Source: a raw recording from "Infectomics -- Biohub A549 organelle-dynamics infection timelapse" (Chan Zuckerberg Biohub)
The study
Live human lung adenocarcinoma cells (A549) carrying a fluorescent organelle reporter are imaged in 3D over time on Mantis, a label-free and light-sheet fluorescence microscope, to follow organelles with and without virus infection. With this marker, the archive holds uninfected and Dengue virus (MOI 5) fields.

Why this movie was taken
It is one of 12 uninfected control fields (no virus or vehicle added), a baseline for the infected wells. It was not selected for any event and may be uneventful. Top panel: fluorescence, green = TOMM20 (mitochondria). A viral sensor (magenta) is listed, but this well shows only background there, so its cells appear to lack it. Bottom panel: label-free phase of the same field, one plane. 0.168 µm per pixel; 33 frames, 24.9 min apart, from 5 to 18.3 h after the other wells were infected. Frames 5-6, 13 and 15 are empty in the archive and shown black. Fluorescence is a projection that may not span the full cell depth, shown with gamma 0.7 and fixed contrast; the brightest parts can saturate. Bleaching, drift and focus are uncorrected. Fields of one well may overlap.

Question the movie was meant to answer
In uninfected cells, how are mitochondria distributed and shaped, and do they, the cells or the signal change over these hours?

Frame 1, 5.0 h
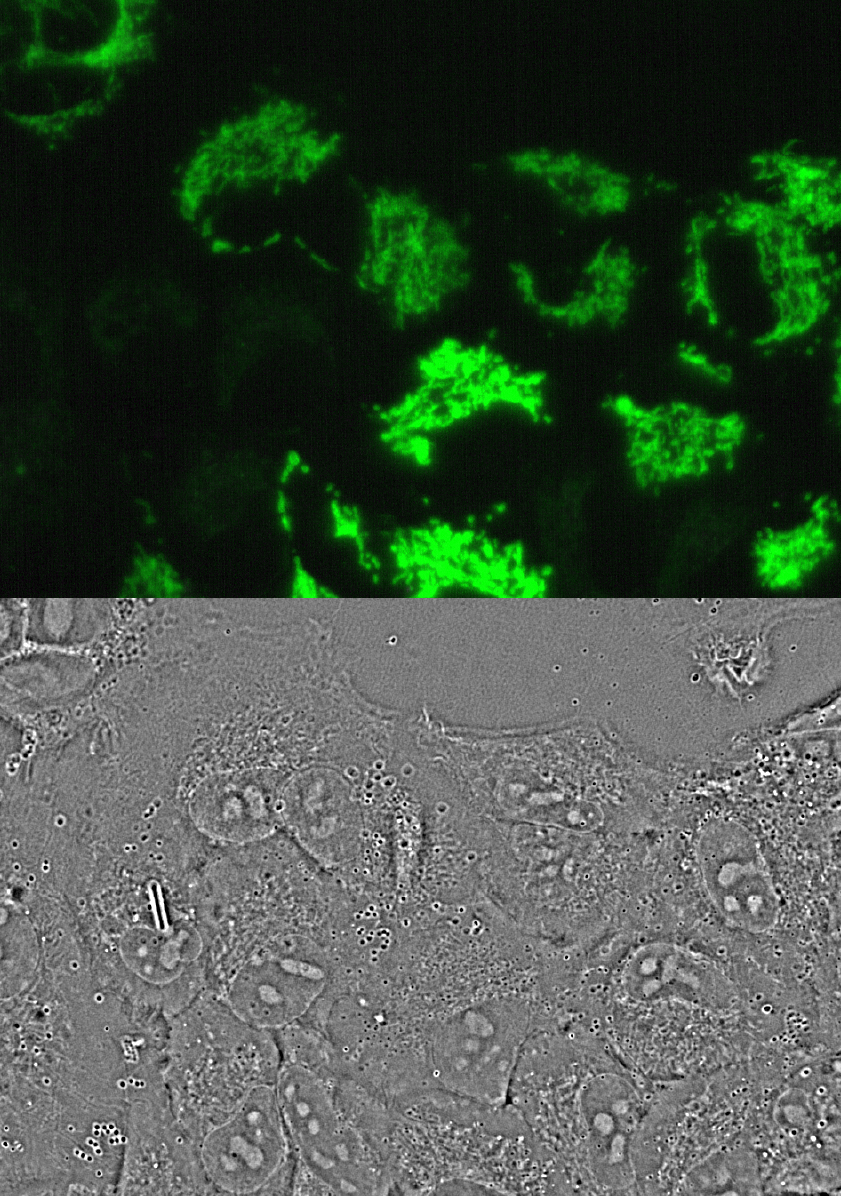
These are A549 lung epithelial cells in a nearly confluent sheet that borders a cell-free gap, and the reporter marks TOMM20, a receptor of the outer-membrane complex that imports proteins into mitochondria. From other work, fission by DRP1 and fusion by mitofusins and OPA1 set mitochondrial shape, while kinesin and dynein position the organelles along microtubules. Dengue virus is reported to disturb this balance, so these uninfected cells show how much the network changes without virus.

The cells now look healthy and in interphase, with intact oval nuclei, prominent nucleoli and no rounded mitotic cells. Their mitochondria gather beside the nucleus, often as a one-sided cap or crescent, and leave the thin lamella facing the gap almost empty. This probably reflects dynein-driven clustering near the centrosome, in the thicker part of the cell. Where single organelles resolve, they form threads and short rods in a dense mesh, with a few isolated fragments and one small ring. The apparent clumps in the brightest cells may be saturation or overlap in the projection.

Reporter level differs greatly between neighbours: several cells with normal nuclei and granular cytoplasm are almost dark. They probably express little reporter rather than lack mitochondria, so brightness cannot be read as mitochondrial mass.

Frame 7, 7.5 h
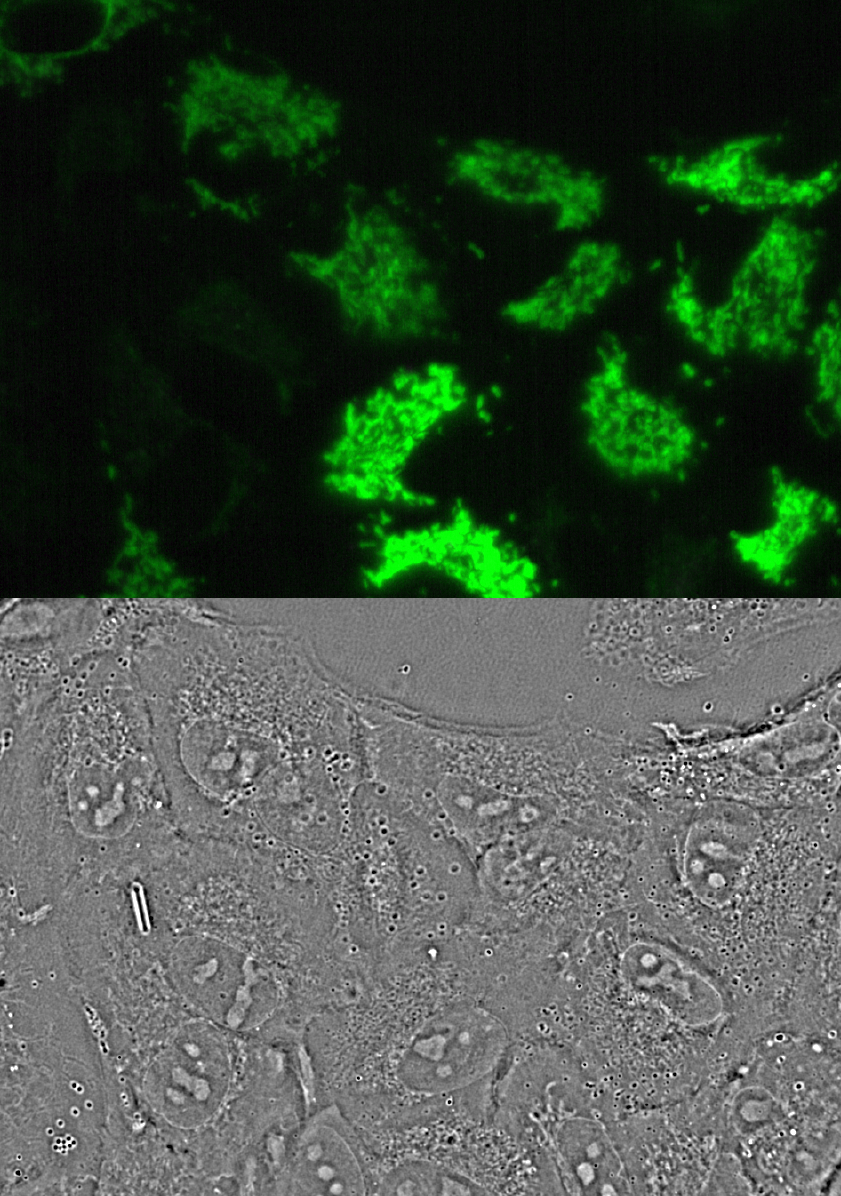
The cells keep their mitochondria beside the nucleus but keep rearranging them, so even without virus the network is remodelled within an hour or two. In one cell, the strand that looked isolated at 5.0 h proves to be part of an arc hugging the far side of its nucleus. The arc is complete by 5.4 h, breaks into pieces by 6.2 h and is largely gone by 7.5 h, leaving a one-sided mass with a few rods. Fission may contribute, but motor-driven withdrawal or movement of the nucleus could also do this. The neighbour's crescent shortens into a compact lens, and the brightest cell's cap shifts around its nucleus, probably as centrosome and nucleus reposition during crawling.

The sheet itself is motile: a dim cell has probably migrated past its neighbours, and a flat, granular cell margin has spread into the gap from the opposite side. No cell visibly divides or dies, and relative reporter levels persist, with no clear shift toward general fragmentation.

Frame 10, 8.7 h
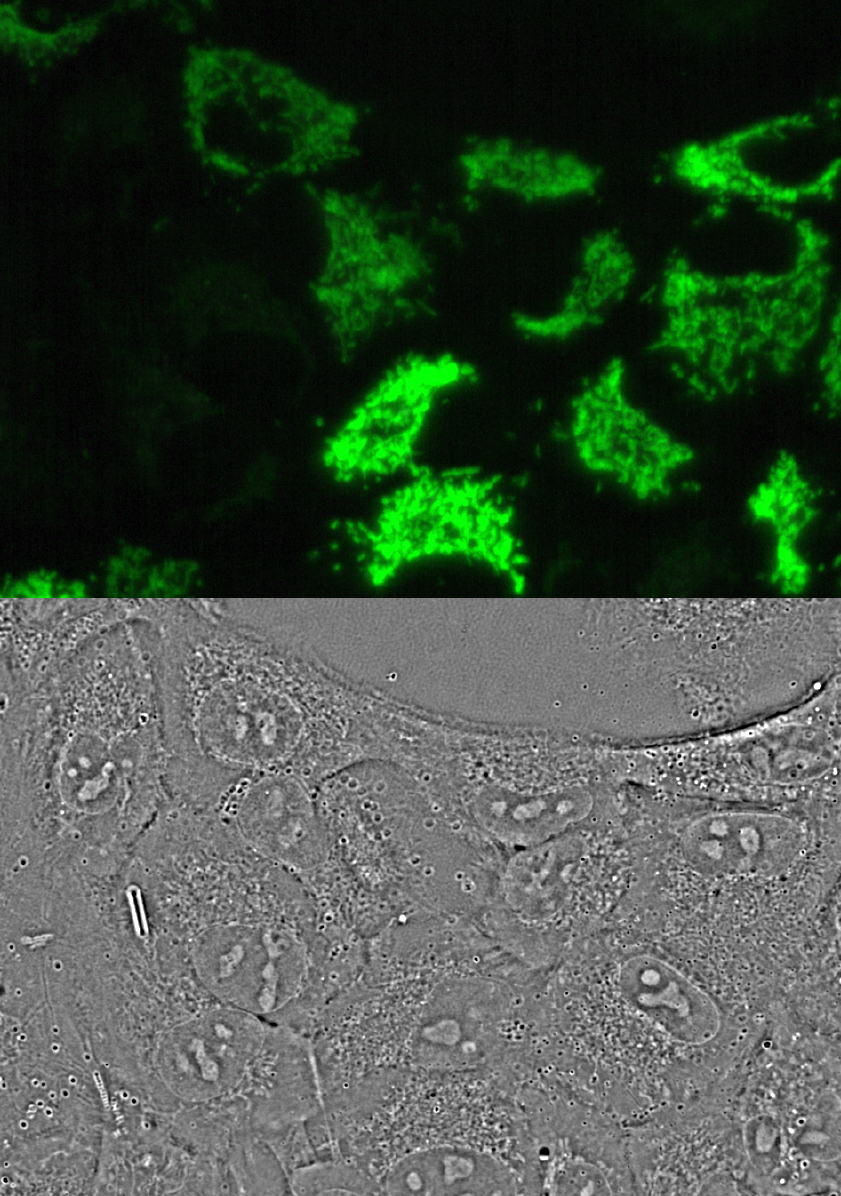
The cells keep turning their nuclei and re-wrapping mitochondria around them, with no net drift toward one shape. In one bright cell set back from the gap, the nucleus rotates about a quarter turn by 8.3 h, its nucleoli turning with it, while the mitochondrial mass swings from beside it to beneath it and spreads. Dynein pulling on the nuclear envelope is known to rotate nuclei in other cells and probably acts here.

Two cells at the gap edge now enclose their nuclei in mitochondrial rings. The cell diagonally below the rotating one sends a thin, beaded arc around its nucleus at 8.3 h, and it is gone by 8.7 h. Such arcs therefore come and go within about 25 minutes, favouring transport or nuclear movement over lasting fragmentation.

Threads look longest at 8.3 h and blurrier at 8.7 h, probably from focus rather than a burst of fusion. The gap margin stays smooth and concave, perhaps under actomyosin tension, and no cell visibly divides or dies.

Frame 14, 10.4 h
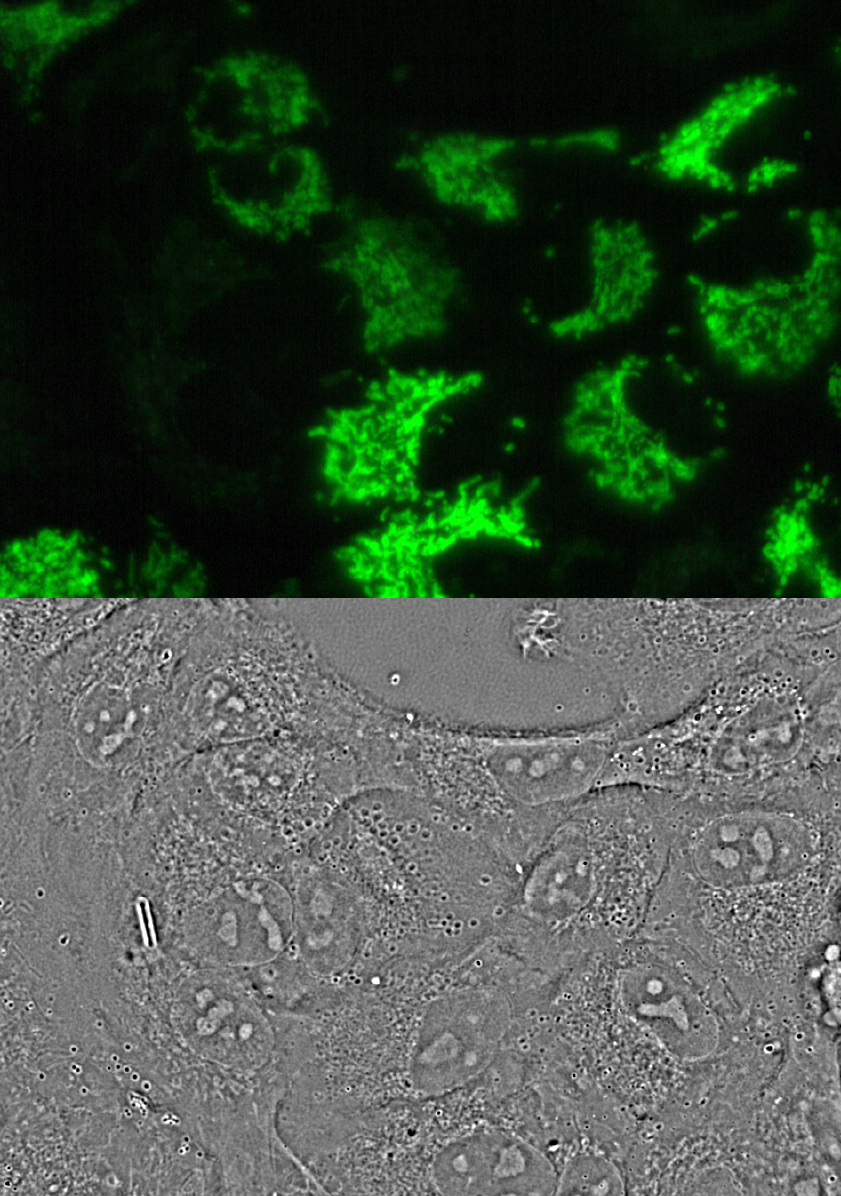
The cell at the gap edge whose nucleus was ringed by mitochondria divides, the first mitosis seen here. By 9.2 h its nuclear outline has faded and TOMM20-positive specks lie where mitochondria had been excluded, which suggests the nuclear envelope is breaking down. By 9.6 h the cell has rounded up, still tethered to the sheet by a thin strand, and its mitochondria are small, scattered pieces. In other cells, CDK1 drives this fission by activating DRP1, helping share mitochondria between daughters. The dimmer signal may partly reflect cell height.

Cytokinesis itself falls in an unrecorded frame, but by 10.4 h two flattened daughters have re-formed nuclei with several small nucleoli. Each already carries a mitochondrial arc of similar brightness, so both inherited a good share and perinuclear clustering returned within about 50 minutes.

The neighbours only keep reshaping their caps, and one trails a thin strand along the gap side of its nucleus. The mitochondrial dispersal is therefore specific to the dividing cell, and infected wells need mitosis excluded before fragmentation is blamed on virus.

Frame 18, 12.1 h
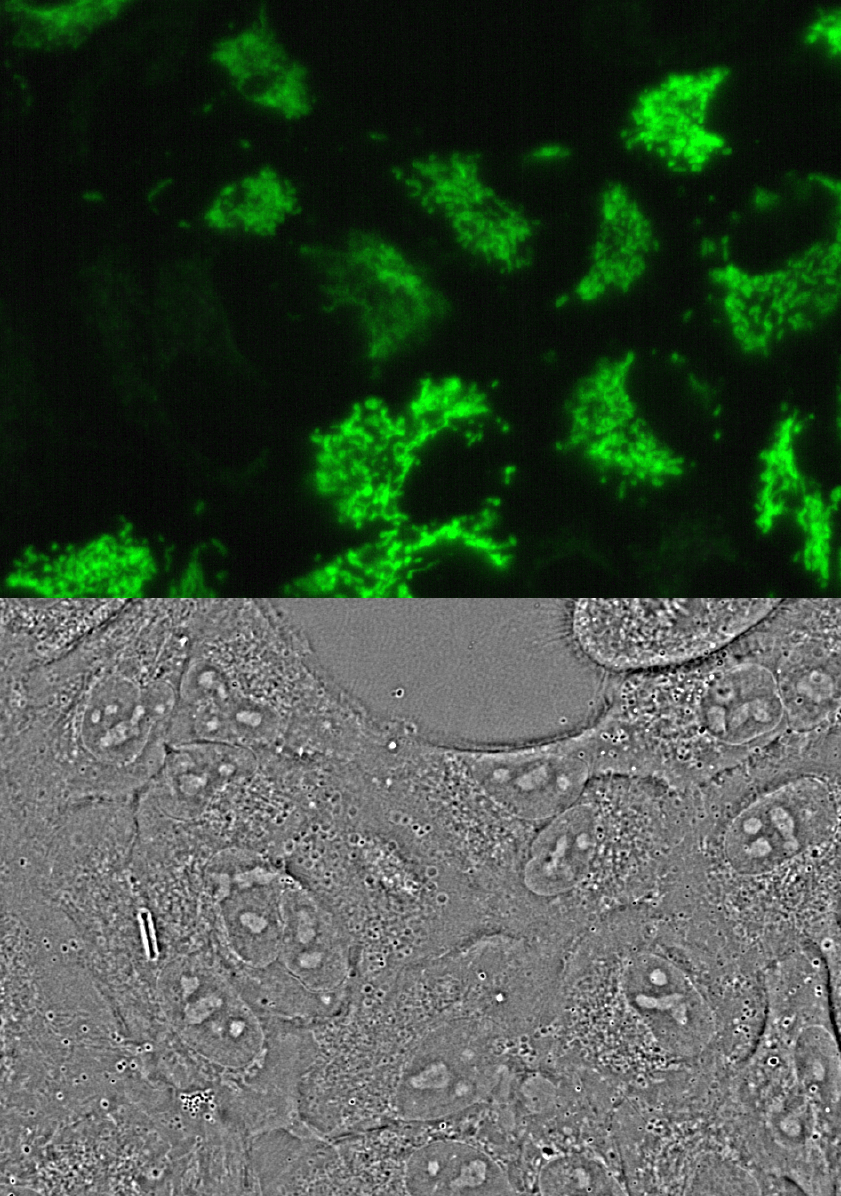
The two daughters re-establish interphase organisation as they move apart. Their open mitochondrial arcs condense into compact one-sided caps by 11.2 h and remain so through 12.1 h, while the lower daughter's several small nucleoli give way to fewer, larger ones. Nucleolar fusion after mitosis is known from other cells and probably explains this. The lower nucleus also ends up on the side of its cap away from the gap, perhaps as the cell repolarises.

In the gap-edge neighbour, the thin mitochondrial strand loses its visible link to the main mass and shrinks to a short island beside the nucleus, through fission, withdrawal or both. The brightest cell's crescent looks more beaded at 12.1 h, but focus varies too much to call this fragmentation.

Across the gap, a flat granular margin advances until 11.7 h, then draws back into a thick, rounded edge fringed with fine fibres by 12.1 h. These are probably retraction fibres of a cell rounding for mitosis. Bar-like material inside it, cut off by the edge of view, resembles condensed chromosomes, though simple contraction cannot be excluded.

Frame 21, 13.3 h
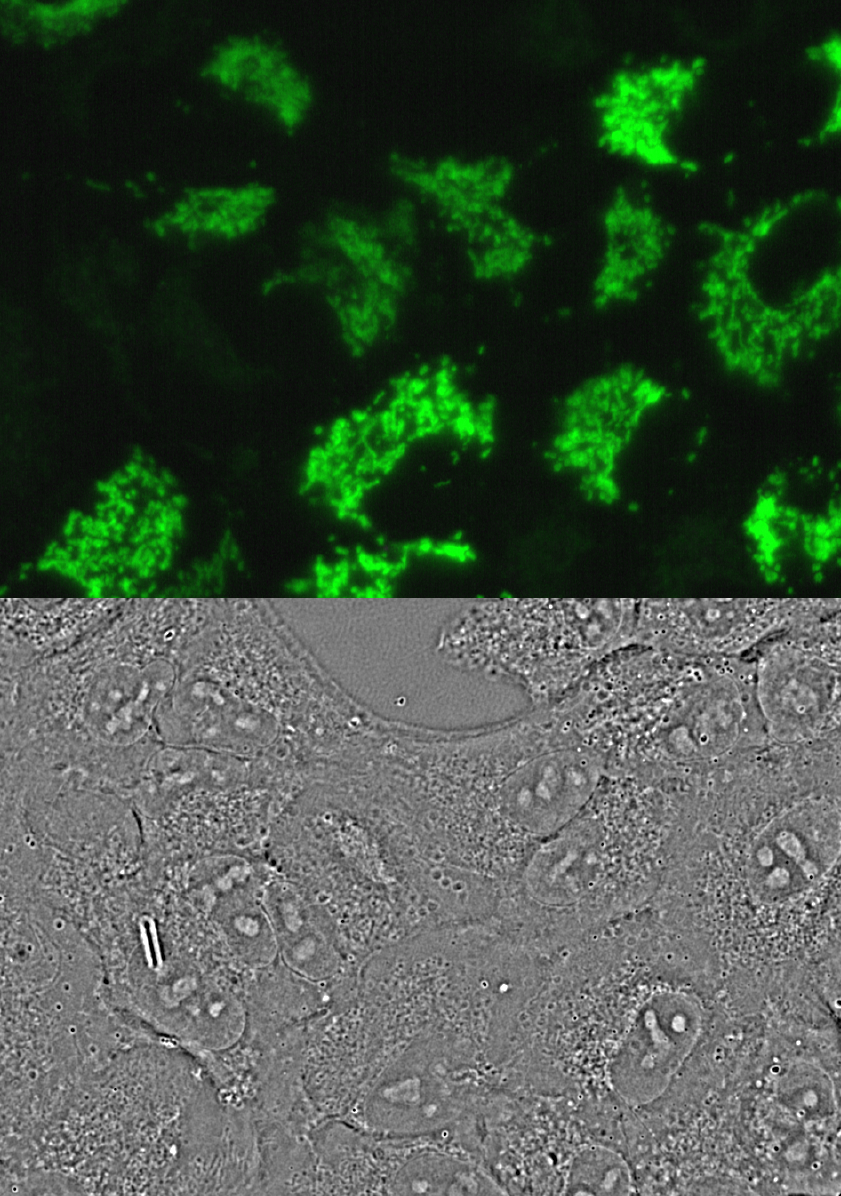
The cell that was rounding across the gap divides, so its thick edge and retraction fibres at 12.1 h did herald mitosis. By 12.5 h a deep cleft separates two rounded bodies, consistent with cytokinesis by an actomyosin ring. By 13.3 h both have flattened into granular cells with nucleoli appearing, and the gap-side daughter's ragged margin has narrowed the gap. Respreading after division therefore helps fill the space here. Both daughters have almost no TOMM20 signal, so mitochondrial inheritance cannot be followed.

In the interphase cells, mitochondria keep moving around the nucleus. In the right-hand cell they extend a beaded strand by 12.5 h that becomes, by 13.3 h, a fuller arc continuous with the main mass. The brightest cell instead gathers its C-shape into a one-sided crescent. The gap-edge cell's island approaches the main mass and is gone by 13.3 h, probably rejoining it by transport, while its nucleus shifts away from the gap. Sharper organelles after 12.9 h probably reflect focus; no general fragmentation appears.

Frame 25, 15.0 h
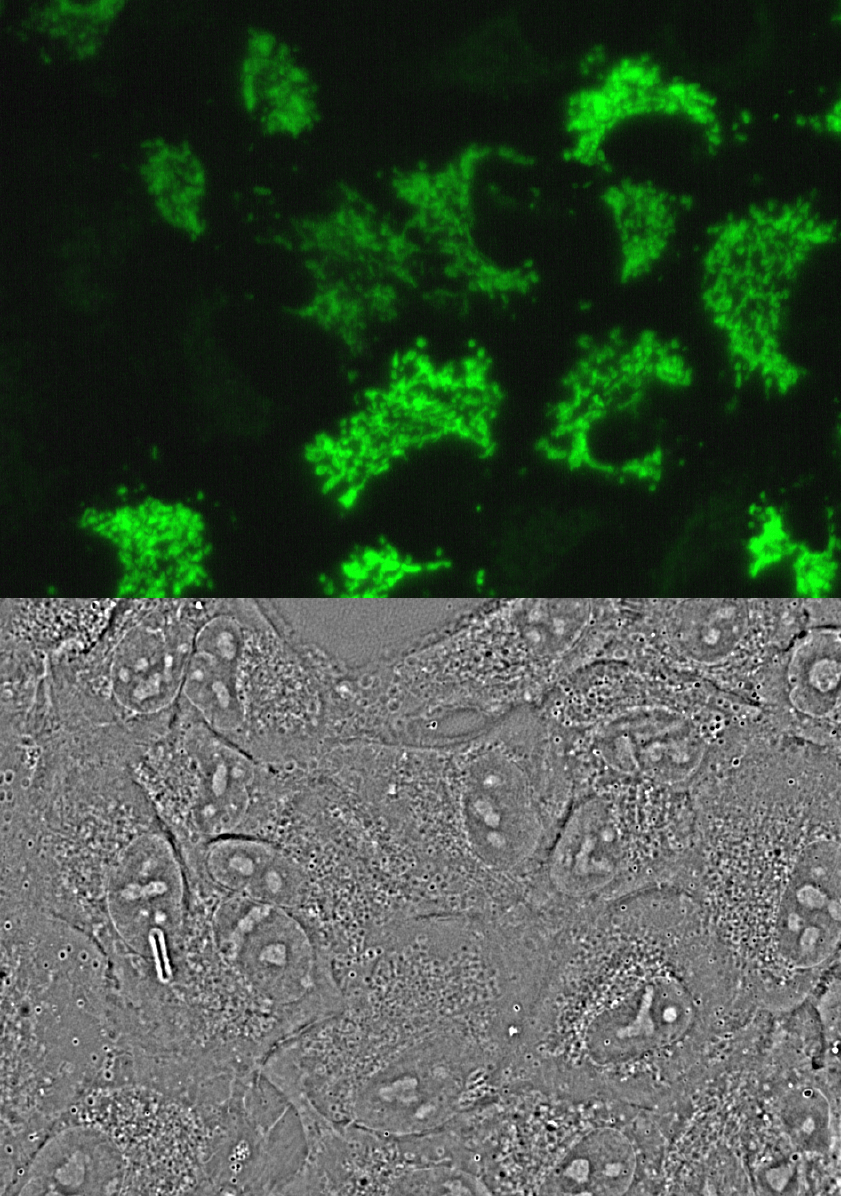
The gap-side daughter keeps spreading after division and reaches the opposite margin by 15.0 h, so two cell fronts meet and only a corner of the gap remains. Crawling and spreading, rather than further division in view, probably drive this late closure. No cell visibly divides or dies.

Nuclei and mitochondria keep rearranging together. In the central cell, the nucleus turns upright around 14.1 h and shifts toward its mitochondria, which by 15.0 h form a C-shaped cup with thin threads along one edge. In a second bright cell, bordering the closing gap, the cap swings over the gap side of the nucleus into an arch. In the lower cell, scattered pieces beneath the nucleus at 14.6 h become a hooked arm continuous with the main mass by 15.0 h, through transport, fusion or both.

The right-hand cell withdraws its arc into a one-sided crescent by 14.1 h, so even an arc joined to the main mass lasts only an hour or two. Blur at 14.6 h and sharper threads at 15.0 h probably reflect focus, and no general fragmentation appears.

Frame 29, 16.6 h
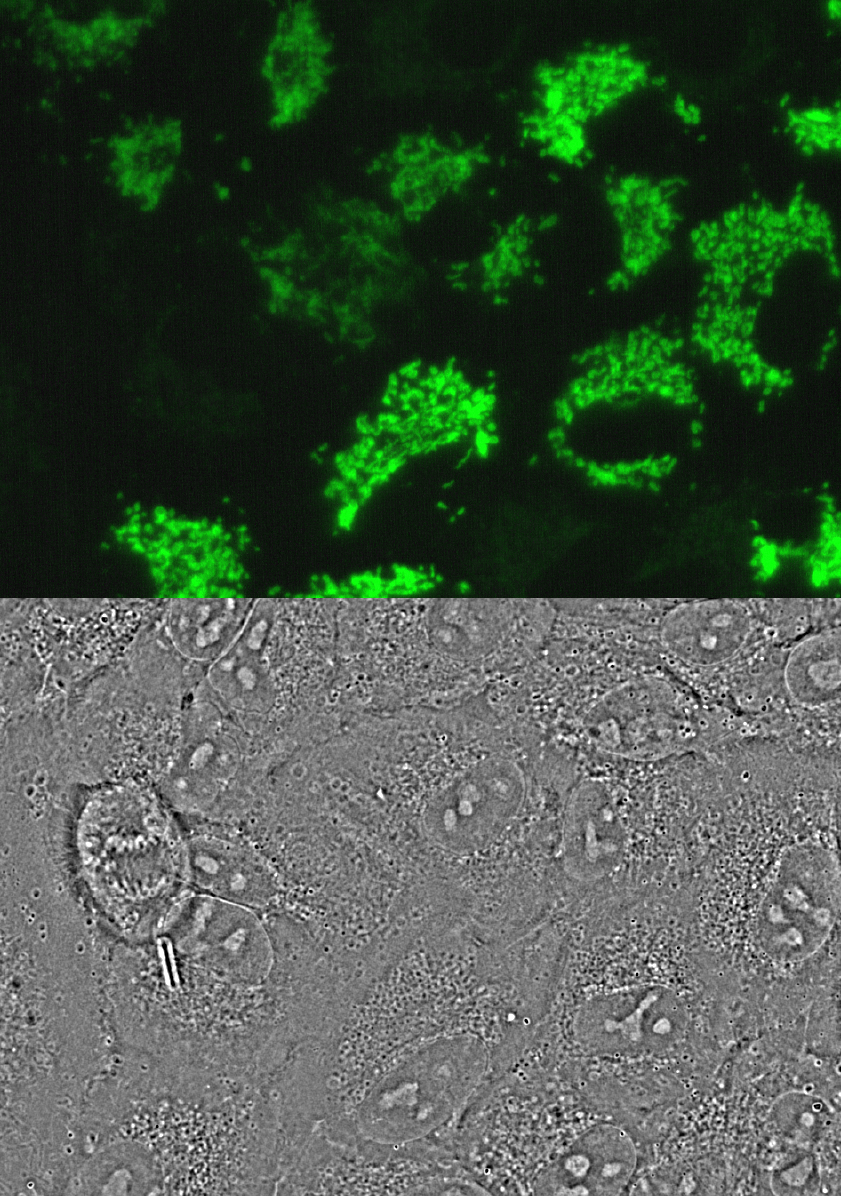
A third division begins, in a cell with almost no TOMM20 signal on the side of the sheet where reporter is sparse. Its nucleus and nucleoli are still intact at 15.8 h; by 16.2 h they are lost in a swelling, granular body, so the nuclear envelope has probably broken down. By 16.6 h the cell is rounded, fringed with probable retraction fibres, and holds two facing bands consistent with chromosomes separating in anaphase. Its mitochondria cannot be followed. The last corner of the gap closes within view by 16.2 h.

In the central cell, the mitochondrial cup's lower arm thins at 15.4 h and by 15.8 h is an island across the nucleus from the main mass, persisting to 16.6 h. The lower cell's hooked arm also separates by 15.4 h, but rods then line the nucleus until a nearly complete beaded ring forms. The arch in the bright cell where the gap closed retreats to one side. Transport, nuclear movement and fission may all contribute.

Short rods predominate at 16.6 h, whereas longer threads were common at 8.3 h in an equally sharp frame. Focus alone therefore does not explain the difference, and interphase mitochondria have probably shortened mildly, without cell-wide fragmentation.

